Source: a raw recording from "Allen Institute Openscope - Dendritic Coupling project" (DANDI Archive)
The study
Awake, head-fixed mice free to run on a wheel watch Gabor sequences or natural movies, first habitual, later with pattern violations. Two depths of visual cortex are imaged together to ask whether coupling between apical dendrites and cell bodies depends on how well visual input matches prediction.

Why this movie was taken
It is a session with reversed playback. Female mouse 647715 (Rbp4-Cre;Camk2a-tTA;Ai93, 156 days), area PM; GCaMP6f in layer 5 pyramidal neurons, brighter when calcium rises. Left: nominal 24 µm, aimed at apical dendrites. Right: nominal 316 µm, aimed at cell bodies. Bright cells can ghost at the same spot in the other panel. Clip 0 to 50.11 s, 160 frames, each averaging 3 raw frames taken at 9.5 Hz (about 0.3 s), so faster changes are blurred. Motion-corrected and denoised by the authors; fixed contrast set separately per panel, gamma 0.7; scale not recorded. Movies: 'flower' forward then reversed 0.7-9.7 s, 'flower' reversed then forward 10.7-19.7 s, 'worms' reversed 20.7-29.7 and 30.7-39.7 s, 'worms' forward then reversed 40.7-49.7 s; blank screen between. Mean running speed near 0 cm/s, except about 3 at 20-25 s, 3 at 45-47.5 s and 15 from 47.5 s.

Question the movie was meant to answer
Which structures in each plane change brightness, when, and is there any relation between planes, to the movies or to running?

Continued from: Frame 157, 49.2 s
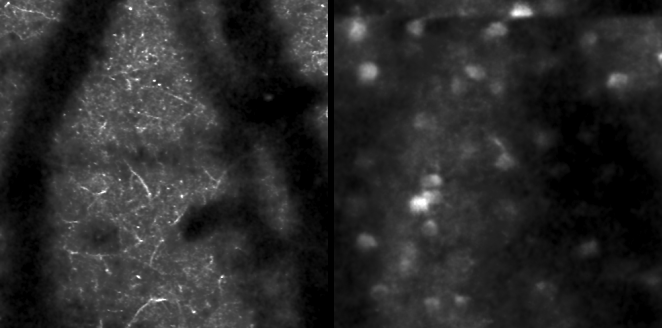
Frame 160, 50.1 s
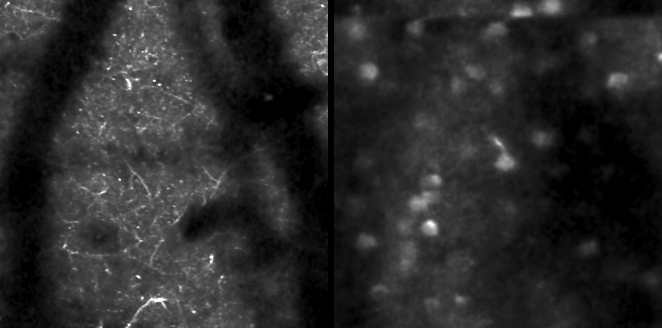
A new group of layer 5 neurons starts firing as the movie ends and earlier bursts decay. The lower chain soma is at rest at 49.5 s, brightens by 49.8 s and is stronger by 50.1 s, when its dim partner rises too. This pair also rose within about half a second of the stops at 9.7 and 19.7 s, but not at 29.7 or 39.7 s, so an offset response is likely though not obligatory. In two other recordings of this mouse, a soma at the matching place fired just after six of ten movie stops, two of them ending forward-only movies; movie offset, rather than violation, is the simpler cause. Fast running cannot explain the earlier stops, when the mouse was still or barely moving.

The central soma and its process brighten together as well, its proximal dendrite filled, and the upper puncta that matched it at 30.3 and 47.3 s flare for a third time. A soma in the edge strip rises with part of the fork's branch set, though the fork itself does not.

In the tuft plane, two lower sites on a curved branch strengthen by 49.5 s, before these somata, and peak near 49.8 s, so their bursts do not explain its onset; the corner soma active from 49.2 s might.

Overall, activity is sparse and selective; several tuft-soma coincidences recur, but violation dependence remains untested.

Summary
Layer 5 pyramidal neurons receive largely local and feedforward input near the soma and feedback in the tuft. Dendritic and backpropagating spikes can couple these compartments, and GCaMP6f reports their calcium. In this movie, firing was sparse and passed between small groups, with most somata near rest at any moment. The flanking soma and the bottom chain soma fired together at 5.4 and 18.9 s. The lower chain soma and a dim partner rose together after the stops at 9.7, 19.7 and 49.7 s. The large upper soma saturated at 11.7 s. The chain site fired strongly at 23.3, 32.5 and 46.3 s, filling its proximal dendrite too. Tuft branches flared in separate sets: a long branch at 12.0 and 33.7 s, a group of lower branches at 24.3 and 48.2 s, a fork and its companions at 20.5 and 47.6 s, and others between. Tuft calcium usually fell within about a second, often before somatic calcium, as in other work (PMC6974354). The field was quietest from about 39 to 43 s.

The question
Partly answered. In the deep plane, individual somata and a few proximal processes changed; in the shallow plane, branches and puncta did. Several tuft-soma pairings recurred: the central soma with upper puncta at 30.3, 47.3 and 50.1 s, the middle chain soma with others at 3.2, 16.7 and 48.5 s, and the chain site with a corner branch at 32.5, 33.7 and 46.3 s. Others failed on repetition; the middle chain soma's 9.8 s burst barely reached its puncta. This resembles single-neuron work in V1, where about 40% of somatic events fade before the tuft but very few tuft events lack a somatic one (PMC6974354). No connecting trunk was seen, so coupling within one cell is unproven. Locking to movie content was weak: the chain site fired 2.6 and 1.8 s into the repeated reversed "worms", and the upper-edge soma 8.3 and 7.7 s, while other responses did not recur. The clearest stimulus relation was firing after movies ended. Multi-branch tuft events came during running and, at 37.5 s, while still. Violation dependence is not answered.

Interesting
First, the lower chain soma began firing within about 0.5 s of three of five movie stops. A soma at the matching place did so at six of ten stops in two other recordings of this mouse, including after forward-only movies. This could be an offset response to the blank screen. Confidence is moderate. Averaging over every stop in the session, with varied blank lengths, would test it.

Second, the same separated lower tuft branches lit and faded together at 24.3 and 48.2 s, each time with one edge-strip soma, while the 20.5 and 47.6 s set went with another. They could be two neurons' tufts undergoing global calcium spikes. Confidence is moderate for the recurring sets, low for the parent cells and for any role of arousal. Sparse labelling, a z-stack tracing the trunk and pupil tracking would test this.

Third, two slanted segments either side of a vessel fired at 1.3 and 26.2 s, each time with a dim soma beside the chain; that soma rose again at 49.8 s without them. It could be their parent, its tuft recruited only by some bursts. Confidence is low. Tracing its trunk, then imaging soma and tuft faster, would test it.

